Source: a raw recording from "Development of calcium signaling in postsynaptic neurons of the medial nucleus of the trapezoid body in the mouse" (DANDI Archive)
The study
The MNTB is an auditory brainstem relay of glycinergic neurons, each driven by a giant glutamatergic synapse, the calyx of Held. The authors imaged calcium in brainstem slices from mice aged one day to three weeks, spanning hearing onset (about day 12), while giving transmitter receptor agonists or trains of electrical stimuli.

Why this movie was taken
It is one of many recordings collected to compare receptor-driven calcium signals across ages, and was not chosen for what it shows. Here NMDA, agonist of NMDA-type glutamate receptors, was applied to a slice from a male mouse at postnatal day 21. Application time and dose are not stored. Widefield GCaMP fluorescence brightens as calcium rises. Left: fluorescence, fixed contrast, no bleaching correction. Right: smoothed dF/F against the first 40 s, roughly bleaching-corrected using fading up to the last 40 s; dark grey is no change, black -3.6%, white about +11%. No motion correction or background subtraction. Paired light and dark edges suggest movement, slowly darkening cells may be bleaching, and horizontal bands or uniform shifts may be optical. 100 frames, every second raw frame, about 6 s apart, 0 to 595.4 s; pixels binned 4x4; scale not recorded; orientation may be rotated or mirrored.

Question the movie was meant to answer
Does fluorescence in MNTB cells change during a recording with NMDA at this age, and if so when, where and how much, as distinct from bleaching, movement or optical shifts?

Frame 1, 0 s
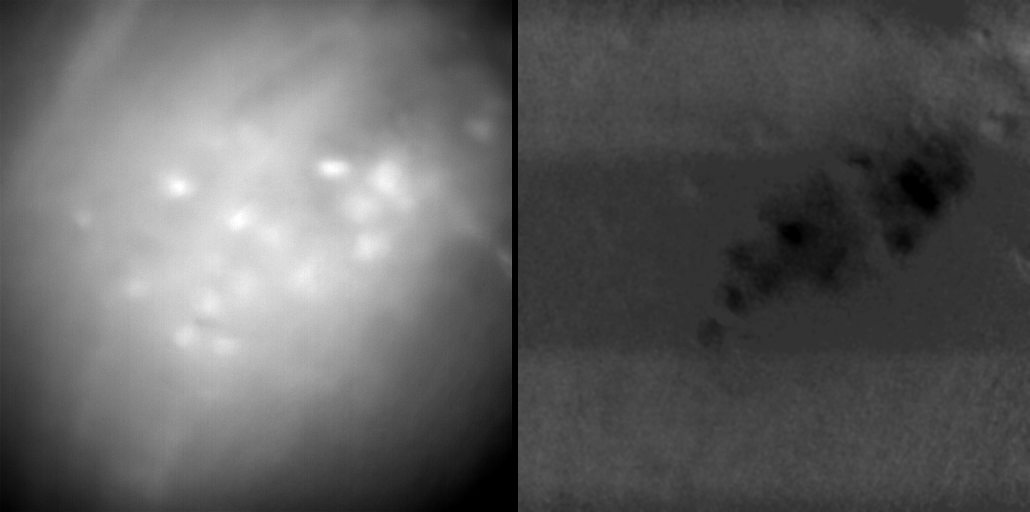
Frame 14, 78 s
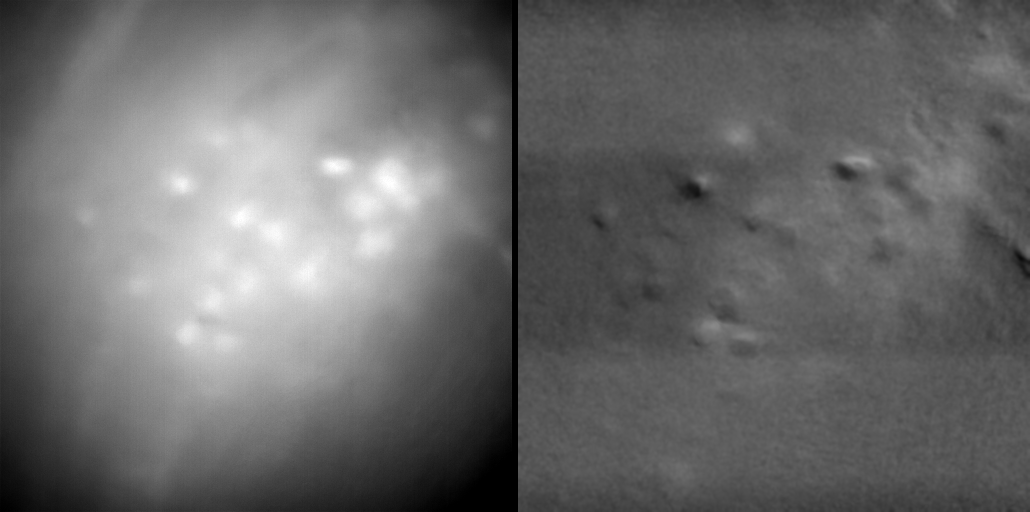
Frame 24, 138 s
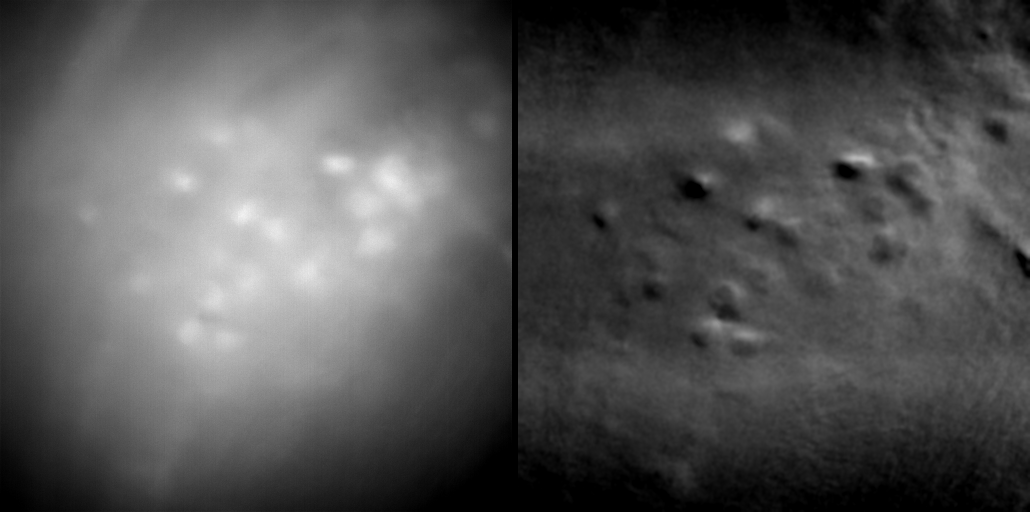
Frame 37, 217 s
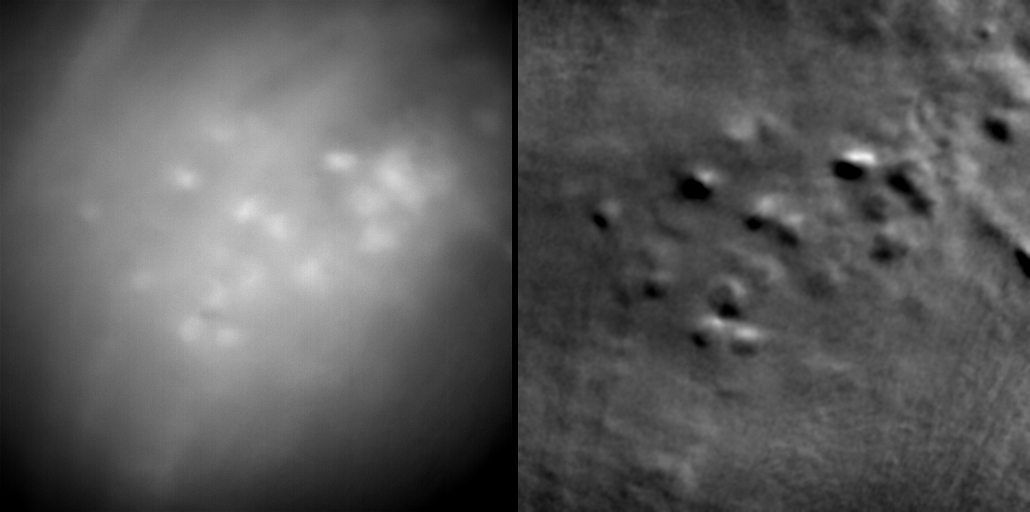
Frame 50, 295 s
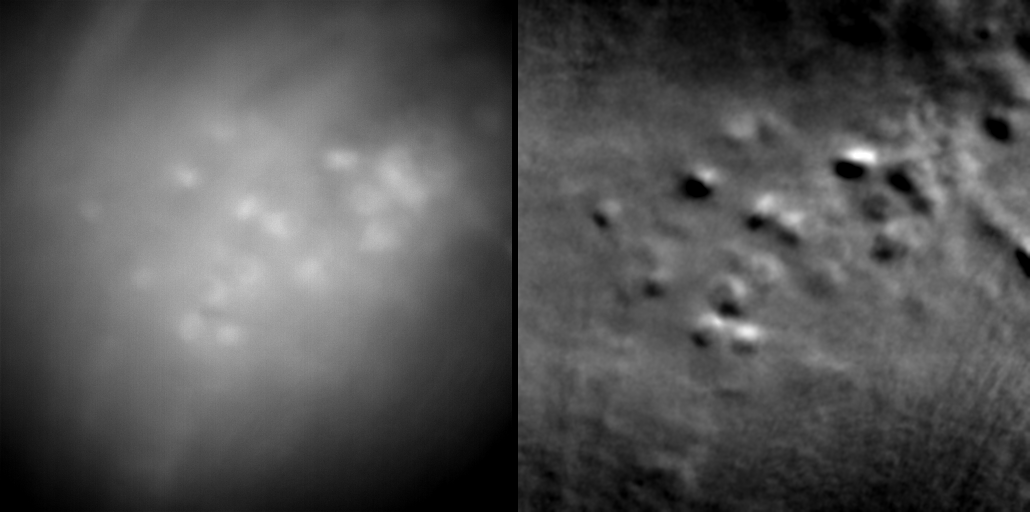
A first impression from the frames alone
The early 3.5% 'calcium rise' in the oblique band could be detector saturation (clipping) ending as the brightest pixels bleach. Seen: the dF/F deficit at 0 s overlaps some of the brightest raw regions. It is deepest at the cluster core and a central soma. At 12 s the residue is mainly in the cluster, and by 30 s the region is almost featureless. Notes: the band gains quickly, then holds a lead that slowly shrinks. Inference: if these pixels started at the camera ceiling, they could not show early bleaching. A bleaching correction would then turn flat fluorescence into an apparent rise that levels off as each pixel leaves the ceiling. F0 would also be underestimated, leaving a lasting lead. This explains the local shape, the order of recovery and the absence of such a rise in other recordings with the same start, without any calcium entry. Against it, at least two very bright somata were judged spared, though one of them has a small dark spot at 0 s. The display cannot show whether the raw camera data were clipped. A real calcium rise or settling into focus remains possible. The strongest calcium candidate in the movie depends on this point.

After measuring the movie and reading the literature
Early brightening of neurons is not camera clipping
In one brain slice, 7 of 16 measured neurons really brighten by about 2-4% in the first 25 seconds while the brightest ones do not, which rules against an overexposed camera and fits, without proving, a local calcium rise of unknown cause.

The tests that would settle this cannot be run here: the raw 16-bit frames, a reference channel and the drug time are missing. What can be tested goes against the first reader's explanation.

The pattern is there. An oblique group of MNTB neurons starts dark in the bleach-corrected panel and catches up within about 30 s. The proposal was that these pixels began at the camera ceiling. But a clipped pixel cannot brighten; it stays flat and then falls. In the uncorrected fluorescence 7 of 16 somata gain 1.7-4.2% by 24 s, and 1.2-2.8% over the surrounding ring by 18 s, more than any of the 16 gains in an 18 s interval after frame 21. Noise in the band equals that of equally bright pixels outside from the first frame pair, whereas clipping simulated frames collapsed the noise from 39 to 6 units. The three brightest somata, none of them among the seven, do not join in. Display-ceiling pixels become more common during the rise, not rarer. Averaging 4x4 pixels could hide a few clipped ones, but could not turn a fall into a rise. Clipping is about 2% likely.

What is it? The rise is partly organised by cell. With local shift, gradient and blur left free, the contrast of all 7 somata grows by 10-60%, beyond each soma's own later variation; one soma outside the seven also passes at two of three times, and a simpler contrast measure separates only 5 of 7 from scatter. About half of the change around the central soma is diffuse. Most of the rise falls between 6 and 18 s while tissue drift continues steadily. Illumination flicker leaves the centre rows steady in that interval. A local calcium rise is the best account, about 70%; local focus change and indicator photophysics are the main rivals, about 10% each.

The cause is untested. In comparison movies the rises begin after 78 s (P7) or are present by about 180 s (P14), so this one probably precedes NMDA, but that is inference. None of five other movies repeats it.

The nearest paper opened is the source paper, which reports NMDA responses nearly absent at P21 and averages 8-12 cells normalised to the initial response. In the passages read it mentions neither this event nor saturation. If the baseline were the first frame, this rise could be counted as a drug response. All that is left as new is one unexplained onset event in one slice. The candidate survives the clipping test; it is not yet a discovery.

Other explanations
1. Camera clipping ending as pixels bleach, about 2%. The direct raw-data histogram could not be run. Against: raw fluorescence increases, whereas simulated clipping gives a flat or falling trace (-0.1%); 3 of 3 brightest somata stay flat; noise in the band is normal from the first pair (29.3 in, 29.3 out at matched intensity), while simulated clipping drops it from 39 to 6; levels reach about 7,900 while the same subject's other movie is displayed to 16,270 and the paper tabulates 64,264. Partial clipping hidden by 4x4 averaging would flatten a trace but could not turn a fall into a rise.
2. Level-dependent camera nonlinearity, about 2%. For it: the median surround-corrected change does grow with level from 6400 to 7700 units (-0.55 to +1.5%). Against: it falls to +0.3% at 7700-7881 and spreads from -0.9 to +3.4% at 7500-7700.
3. Local focus or movement, about 10%. For it: drift is real (1.3 px by 30 s, 19 px by the end), and shift, gain, offset and Laplacian terms explain 42% of change over the window. Against: only 31% or 22% within the band, and 7 of 7 gains survive a free per-soma fit.
4. Shadow or illumination, about 6%. Flicker is row-wise or whole-field and the centre rows stay within 0.3% in frames 1-5; a pure shadow would not raise contrast cell by cell.
5. Indicator photophysics or unequal bleaching, about 10%. GCaMP green-to-red conversion (PMC4575167) lowers green; would have to be cell-specific and absent in other movies.

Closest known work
Nearest opened paper: PMC13679670 (source): same preparation, agonist-driven calcium rises as cell averages, NMDA nearly ineffective at P21. Left as new: only that 7 of 16 somata in one P21 recording brighten within 12-18 s of its start. PMC4575167 (opened, passages): blue-light green-to-red conversion of GCaMP; there green falls, here it rises in some cells. Abstract only: PMC11232372 (calcium-loaded, GCaMP-filled neurons at the surface of neonatal cortical slices; a lead for the bright unresponsive somata, different region and age); PMC5209361 (spontaneous waves in embryonic brainstem; different age). Searches on saturation artefacts and mature MNTB spontaneous calcium gave no direct match.

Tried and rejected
Clipping: rejected on raw trend, noise, intensity matching and spared brightest cells, with a simulated clip as positive control. Bleaching correction as cause: rejected, since the rise is in the uncorrected panel. Motion/focus: global fit, then per-soma fit with null comparisons. Row flicker: excluded for centre rows during the step. The +1.5% step at frame 15 and -2.8% step at frame 18 affect band and comparison pixels alike, so are not a local response. After frame 7 the largest band/ring step is 0.19%; single-soma bumps up to 1.09% over 18 s occur later and were not interpreted. Part of a check failed on a script error, and the amplitudes of checks were redone with the right exponent.
Processing: the movie keeps every second raw frame, averages 4x4 pixels and is 8-bit and video-encoded. Skipping limits onset timing to about 6 s; averaging could hide isolated clipped pixels; neither would by itself make a cell-specific rise in the uncorrected panel. Widefield projection mixes depths, so the diffuse part may be out-of-focus light.

